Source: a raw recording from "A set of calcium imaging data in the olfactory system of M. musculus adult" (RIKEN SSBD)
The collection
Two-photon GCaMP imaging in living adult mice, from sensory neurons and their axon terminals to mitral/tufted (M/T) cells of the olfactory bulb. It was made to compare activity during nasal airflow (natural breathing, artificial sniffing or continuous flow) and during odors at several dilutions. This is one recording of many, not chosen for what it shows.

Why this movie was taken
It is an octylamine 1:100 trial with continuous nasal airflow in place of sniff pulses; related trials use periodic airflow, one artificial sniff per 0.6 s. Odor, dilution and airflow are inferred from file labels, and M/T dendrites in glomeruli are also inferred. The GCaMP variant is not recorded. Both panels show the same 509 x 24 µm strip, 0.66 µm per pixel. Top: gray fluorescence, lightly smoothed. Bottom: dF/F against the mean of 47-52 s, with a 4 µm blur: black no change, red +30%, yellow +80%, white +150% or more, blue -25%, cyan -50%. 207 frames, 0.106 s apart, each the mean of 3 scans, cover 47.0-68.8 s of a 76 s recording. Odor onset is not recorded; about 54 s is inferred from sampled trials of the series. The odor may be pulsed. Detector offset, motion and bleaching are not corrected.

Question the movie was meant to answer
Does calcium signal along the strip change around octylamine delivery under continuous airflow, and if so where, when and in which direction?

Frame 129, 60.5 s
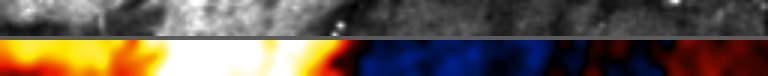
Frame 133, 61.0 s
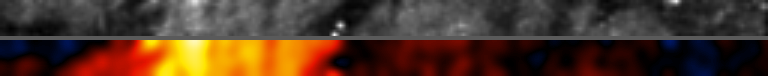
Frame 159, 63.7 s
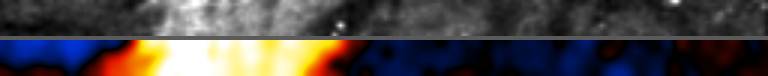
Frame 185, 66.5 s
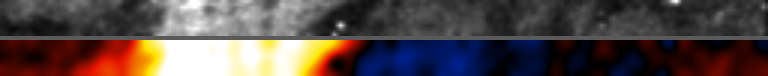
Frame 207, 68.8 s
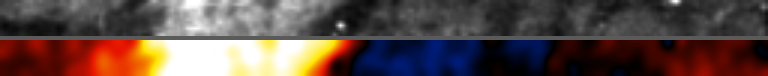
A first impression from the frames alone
Activity rebuilds slowly into a non-rhythmic plateau after the odor pulses stop. Seen: calcium falls to about 60% above its mean near 61.2 s, climbs smoothly over about 2 s to about 140%, then holds to 68.8 s without decay or 0.6 s beat. During the pulses the same tissue switched on within about 0.1 s and lost much of its signal within about 0.3 s, so slow indicator clearance cannot explain a rise from a trough or an 8 s plateau. The end patch, which led at onset, does not join, so a simple rule that the leading glomerulus is the more sensitive one does not predict which stays active. Inference: lingering octylamine acting on receptors that do not desensitize, a sensory-neuron after-response, or persistent mitral/tufted firing released when phasic inhibition stops. Under periodic airflow the rebuilt signal was noted to follow the airflow, which favours at least some ongoing sensory input.

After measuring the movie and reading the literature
One smell-bulb patch re-activates after the odor stops
After a six-second train of octylamine pulses, one patch of a mouse's olfactory bulb dips briefly and then climbs back to strong activity lasting to the end of the clip (3 of 3 recordings of what looks like one field), and under pulsed air this after-activity swings about half a cycle out of step with its neighbors (2 of 2 recordings); the cause is untested.

First, the limits. No odor sensor, valve record, blank, lower dilution or sensory-terminal movie could be opened, and the three movies probably show one glomerulus in one animal. The cause of the after-activity is therefore untested.

Under continuous nasal air, region A still beat every 0.6 s during octylamine, so the odor was probably pulsed. A rose in about 0.2-0.3 s and lost much of its signal between pulses. After the train it fell to a trough at 61.2 s, climbed with a time constant of 1 s to 1.24 times its pulse-train mean, and held there without measurable decay or beat. The first reader's main observation is right. One part needs narrowing: the end patch is not merely left out but sinks below baseline, then creeps above it by the end of the clip.

The trough and rebuild occur in 3 of 3 movies. Under periodic air (2 of 2), A's after-activity beats strongly, but in antiphase to neighbor B in 18 of 18 cycles, against 0 of 18 baseline and 0 of 16 odor cycles. C and D stay near B; the end patch shifts by about 20 degrees. The colored panel agrees, so gray scaling is not the cause. During odor under continuous air, A and B also alternate, in 8 of 8 cycles.

This qualifies the reader's inference. Following the airflow in antiphase is weaker evidence for ongoing sensory input than following it in step. Retained octylamine, with airflow clearing it or a delayed response, plus a brief offset suppression, is my choice at 45%. Tonic mitral/tufted activity interrupted by airflow-timed inhibition (27%) gains from the A-B alternation. A sensory after-response (20%) remains. Against retained odor: no decay, and a still rising signal in the periodic movies. Against fixed inhibition: the phase drifts, and A's best period is slightly shorter than the airflow's.

Artefacts are unlikely. Lateral drift is at most 0.5 um, frames do not repeat, and neighbors do not rise together with A. Fine structure is largely kept, though its correlation drops from 0.994 to 0.94-0.97, so a small depth change is possible. Three-scan averaging blurs onsets but cannot invert one region. The excerpt ends at 68.8 s, so later decay is unseen.

The probable source, Iwata et al. 2017, could not be read and may plot these trials. The nearest paper opened, PMC13066794, shows long post-odor activity in mouse glomeruli, but inverted relative to the odor pattern. PMC6597857 shows prolonged mitral/tufted excitation. What remains new, within the passages read, is the rebuild in the same glomerulus and its antiphase. Decisive tests: an odor sensor in the nose, terminal imaging after offset, and stopping airflow at 65 s.

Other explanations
1. Tonic mitral/tufted activity interrupted by inhibition timed to airflow, about 27%. FOR: antiphase to B in 18 of 18 post-odor cycles; A and B also beat in antiphase in 8 of 8 odor cycles under continuous flow, consistent with A-B antagonism; PMC6597857 reports prolonged M/T excitation. AGAINST: no inhibition measured; the phase drifts over the plateau (Oca_36 149 to 114 deg) and A's best period is 0.593-0.595 s against 0.5998 s, so locking is not to one fixed phase.
2. Late response to weak residual odor, or airflow clearing retained odor: these are forms of the best explanation and explain antiphase too. A delayed response should be most plausible at about 0.3 s lag; not distinguishable here.
3. Prolonged sensory-neuron after-response, about 20%. FOR: glomerulus-specific, non-decaying. AGAINST: rapid fall between pulses.
4. Valve still delivering full steady odor, about 4%. AGAINST: end patch, D and E fall below baseline in the main movie and the beat reverses phase in the periodic ones. No valve record.
5. Slow GCaMP clearance, excluded: signal rises from a trough.
6. Focus, motion, bleaching, display, about 4%: see artefact checks; Z not directly measured.

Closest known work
Nearest opened: PMC13066794 (passages): odor information in mouse M/T glomerular dendrites persists through a 50 s interval after odor. Same: tissue, method, long after-activity. Differs: OFF patterns anticorrelated with ON; here the ON glomerulus stays active. New here: trough-and-rebuild in an ON glomerulus and its antiphase to airflow-driven neighbors.
PMC6597857 (passages): M/T excitation after one artificial inhalation can outlast sensory input, often longer than the 4 s sniff interval; clean-air inhalation can phasically suppress M/T cells. Same: prolonged excitation and airflow-timed suppression both exist. Differs: no rebuild after a pulse train in the passages read.
PMC3578271 (passages): juxtaglomerular OFF cells; different cells, transient.
PMC6175855 (passages): a few mitral signals outlast light activation; no long plateau.
PMC3610170 (passages): apparent offset responses from sniff bursts in awake mice; airflow is artificial here.
PMC9352350 (passages): amine-sensitive glomeruli, background only.
PMC7378796 and PMC13116878 (passages): sniff- and airflow-locked bulb activity; cite Iwata 2017.
Iwata et al. 2017: not opened.

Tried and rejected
Whole-strip registration gave false locks and was discarded. Exponential fits for end patch, D and E are poorly constrained and used only as 'slow, still rising'. Single-cycle A-B phase in the main movie after odor is meaningless (6 of 9 cycles beyond 90 deg, but also 5 of 12 at baseline, amplitude at noise). Scattered light as the cause of antiphase: rejected, since neighbors beat in the opposite sense and the phase flips at A's borders. Gray-panel scaling: the colored panel at A's edge gives the same phase within 4 deg in both periodic movies. Averaging 3 scans (0.106 s, about 5.6 samples per cycle) blurs onsets and affects all regions of a frame alike, so it cannot invert one region. The 47-68.8 s excerpt hides any later decay; no projection is recorded.

